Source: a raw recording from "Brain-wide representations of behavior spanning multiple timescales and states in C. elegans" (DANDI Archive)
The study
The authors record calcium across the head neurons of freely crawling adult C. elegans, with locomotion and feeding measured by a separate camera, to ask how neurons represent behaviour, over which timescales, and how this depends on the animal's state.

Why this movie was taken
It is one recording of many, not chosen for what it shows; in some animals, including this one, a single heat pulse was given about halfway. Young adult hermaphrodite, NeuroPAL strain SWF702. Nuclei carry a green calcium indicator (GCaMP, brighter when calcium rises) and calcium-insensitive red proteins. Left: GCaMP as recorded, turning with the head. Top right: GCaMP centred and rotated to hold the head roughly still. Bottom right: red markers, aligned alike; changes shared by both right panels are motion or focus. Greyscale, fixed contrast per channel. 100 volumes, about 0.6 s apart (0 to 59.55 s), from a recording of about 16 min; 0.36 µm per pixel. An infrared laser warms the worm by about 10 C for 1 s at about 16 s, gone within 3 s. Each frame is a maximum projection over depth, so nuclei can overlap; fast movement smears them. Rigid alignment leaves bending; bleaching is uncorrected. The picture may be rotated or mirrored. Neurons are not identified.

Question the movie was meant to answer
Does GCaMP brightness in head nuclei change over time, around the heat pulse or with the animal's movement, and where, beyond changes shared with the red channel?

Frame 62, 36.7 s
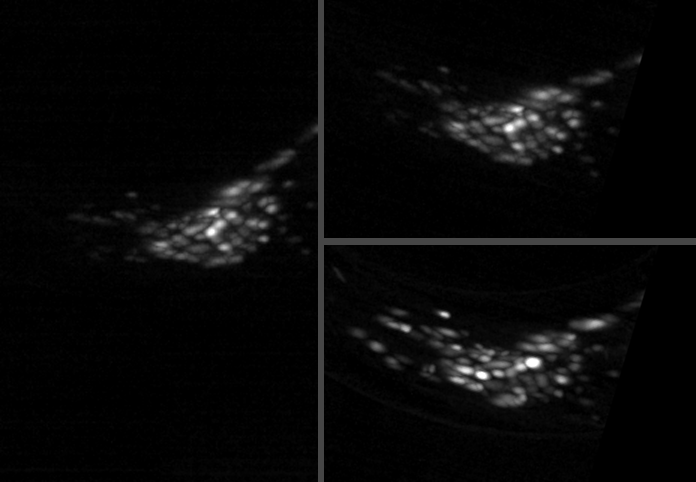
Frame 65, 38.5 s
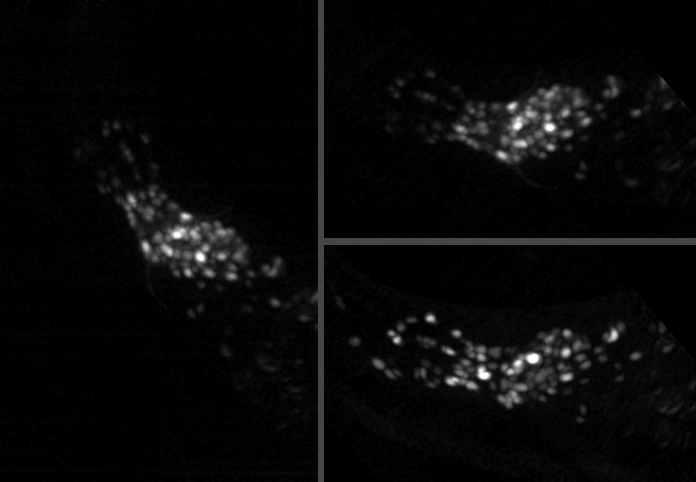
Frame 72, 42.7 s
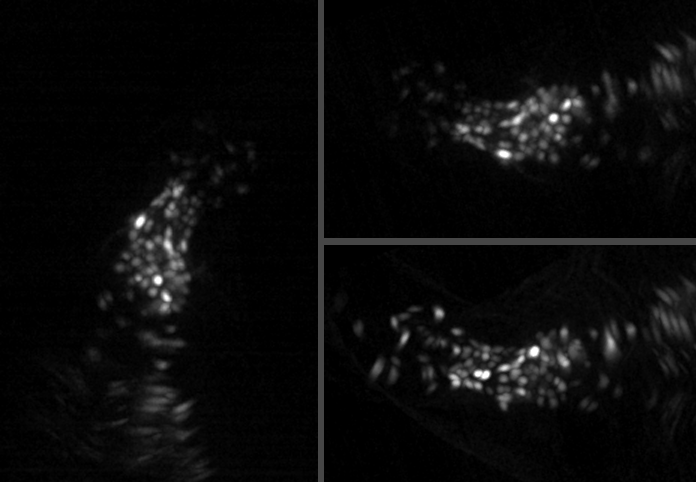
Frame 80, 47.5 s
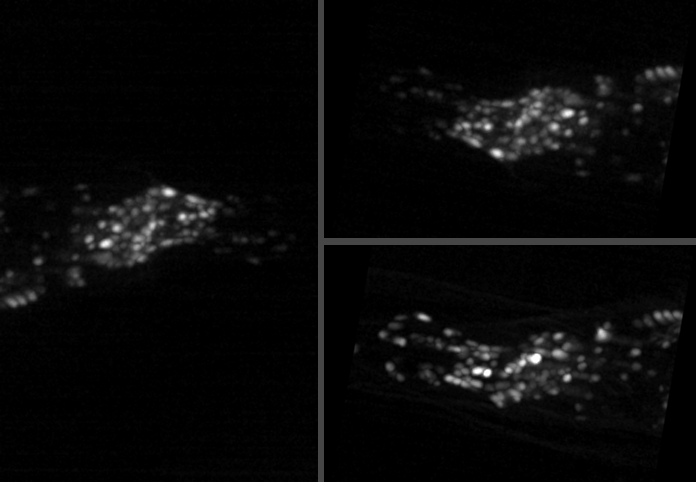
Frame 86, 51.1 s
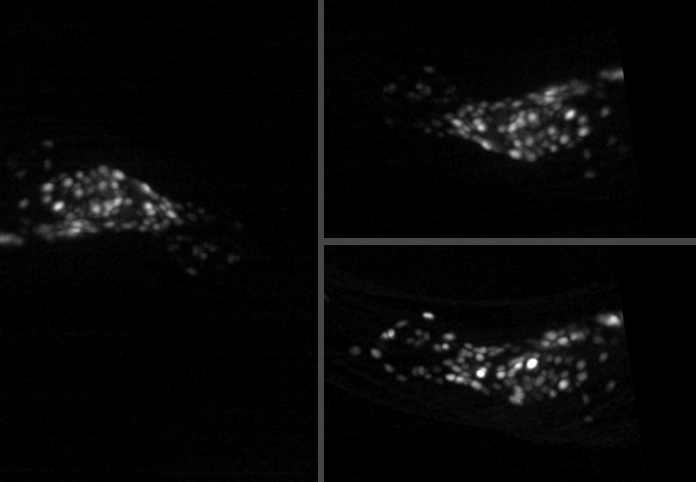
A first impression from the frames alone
The worm turns about by a forward run that loops toward the nuclear-file side, with no separate deep turn seen at the reversal end. Seen in frames: in the unrotated GCaMP view the nose direction turns almost steadily in one sense from 31.9 s to about 50.5 s, by my rough estimate from the contact sheets well over 200 degrees. The sense is toward the file side, probably ventral. Before the pulse and within the heat-evoked reversal, head direction swung by roughly 100 degrees but came back, so undulation alone does not explain it. By the end the nose points nearly opposite to its direction just after the pulse. Established: heat escape is often reversal followed by a sharp ventral (omega) turn. Inference: here the reorientation was spread over a curved run of about 17 s, so a lasting ventral steering bias may replace the discrete turn. The notes describe single bends and do not report this net rotation. It also means that neurons assigned to forward movement in this run might instead report the sustained turn.

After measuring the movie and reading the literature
Heated worm turns round slowly without visible coiling
After backing away from a heat pulse, one worm turned most of the way round toward what is probably its belly side over about 17 seconds and one body length of forward crawling, with no tight bend visible in the front of its body; it is probably a slow, open form of the ordinary turn that follows backing up, and no other worm examined did the same.

What decides this case could not be measured: the whole-body posture and path between 30 and 52 s, which only the behaviour camera recorded. What follows concerns the head and front trunk of one worm.

A worm that backs away from heat normally ends its reversal with a sharp ventral coil, the omega turn. The first reader thought this worm instead came about in a curved forward run. The rotation is real. The nose swung about 275 degrees toward the file of nuclei between 31 and 50 s. Part is half an undulation; like phases give 160 to 190 degrees. During the run the head turned 284 degrees toward the file and 26 back. The front of the body bent only moderately, while the same measure finds deep bends elsewhere, and no tail came into view. Progress was uneven, with a 59 degree sideways sweep near 42 s.

It stands alone: 1 of 12 forward bouts, 1 of 3 heated worms, 0 of 5 other movies. Several measurements speak against a special heat-driven steering state. Before the pulse, after an earlier reversal, the same worm turned the same way at about the same mean rate. Ten of 12 bouts net toward the file. The mean head bend during the run was unremarkable, and bouts with larger offsets did not turn more. Its peak rate was not clearly slow: of seven other reversal ends, five were faster over 3 s but only two over 4.8 s. The run covered about 1.0 mm, one body length.

The plainest reading is a slow, open version of the ordinary post-reversal turn (about 0.5). The first forward head swing of about 134 degrees already meets Donnelly and colleagues' omega criterion. Broekmans and colleagues, the nearest paper, found a similar total reorientation after an infrared pulse, with small biased parts outside the coil. Habitual curving (0.2) and an omega turn hidden behind the field (0.14) remain. Cause and mechanism are untested.

Depth projection cannot create a 160 degree in-plane rotation, though body roll could alter the bend measure. Sampling every 0.6 s blurs the sweep at 42 s. Stage tracking removes the path. The one-minute excerpt holds only two forward bouts from this worm, and the run was picked because it looked unusual.

The idea that forward neurons may report the turn cannot be tested here: a nucleus opposite the file brightens in both forward bouts, and both turn file-ward. The source paper could not be opened; a later preprint says it reports repeated turning after heat.

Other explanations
1. Habitual file-side curving of this worm or of forward crawling here, unrelated to heat or the reversal. For: same mean rate in the bout before the pulse; file-side net in 10 of 12 bouts. Against: both one-sided bouts in this worm followed reversals; no long unprovoked run is in the clip. About 0.2.

2. Conventional omega turn with its deep bend outside the field (about 114 x 174 um of a roughly 1 mm worm). For: abrupt trunk sweep at 42-43 s. Against: no tail or second segment in view and no deep anterior bend; omegas start with a steep head bend. About 0.14.

3. A lasting ventral steering state replacing the escape turn (first reader). For: 17 s of one-sided rotation. Against: 1 of 3 heated worms, similar turning before the pulse, unremarkable bend offset, only 1-1.5 undulations. About 0.08.

4. Passive rotation (stage, contact, slip). The 59 deg sweep could be this; the rest is smooth. As the whole cause about 0.04.

5. Undulation phase or registration artefact: inflates about 175 to 275 deg, cannot remove the turn. Below 0.01.

Corollary on forward neurons: untestable here. One edge nucleus brightens from about 112 (31 s) to about 250, near the top of the display (41-47 s), and falls to about 110 by 54 s, red mostly steady; it is also raised at 9-14 s. Both bouts are forward and both turn file-ward. It was read as a window maximum, which may switch nuclei.

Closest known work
Nearest: PMC5030097 (Broekmans 2016, opened): infrared pulse to the head, reversal, omega turn, mean reorientation about -0.89 pi, with small biased contributions from the reversal and post-turn phases. Same: about 180 deg after heat, turning bias outside the coil. Differs: most rotation there is a coiled pulse. Left as new: one example spread over 17 s without a deep bend in view.

PMC3614513 (Donnelly 2013, opened): touch escape angle 179 deg; omega criterion; ser-2 and tyramine mutants make wider turns; VD- or DD-ablated worms circle at 2.2 or 0.61 body lengths.

PMC3520762 (opened): thermal pulses 0.4-9.1 C give pause, reversal, omega, forward, with constant omega duration; no slow form in the passages read.

PMC13246447 (Kramer 2026, opened): post-reversal turns graded low, mid, omega; SMDV and RIV more active in ventral and higher-angle turns; RME rises through runs. Odour, not heat.

PMC4653917 (opened): gradual curving away from acid, as an alternative to reversal.

PMC13277833 (opened): the second-hand note above.

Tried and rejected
Raw 275 deg as body rotation: rejected after phase matching. Registration error: rejected by scores and by eye. Deep bend in the front body: not found, though the measure finds known deep bends. Tail in view: none. Sustained bend offset as the cause: not supported, since other bouts have larger offsets without more turning. Repeat in other heated worms: none. Separating forward drive from turning in the brightening nucleus: not possible. Published wild-type curving rate: searched, not obtained, not used. Withdrawn from my first draft: that turns in other movies were mostly faster (true at 3 s, not at 4.8 s) and that other bouts largely cancel (not true of several).

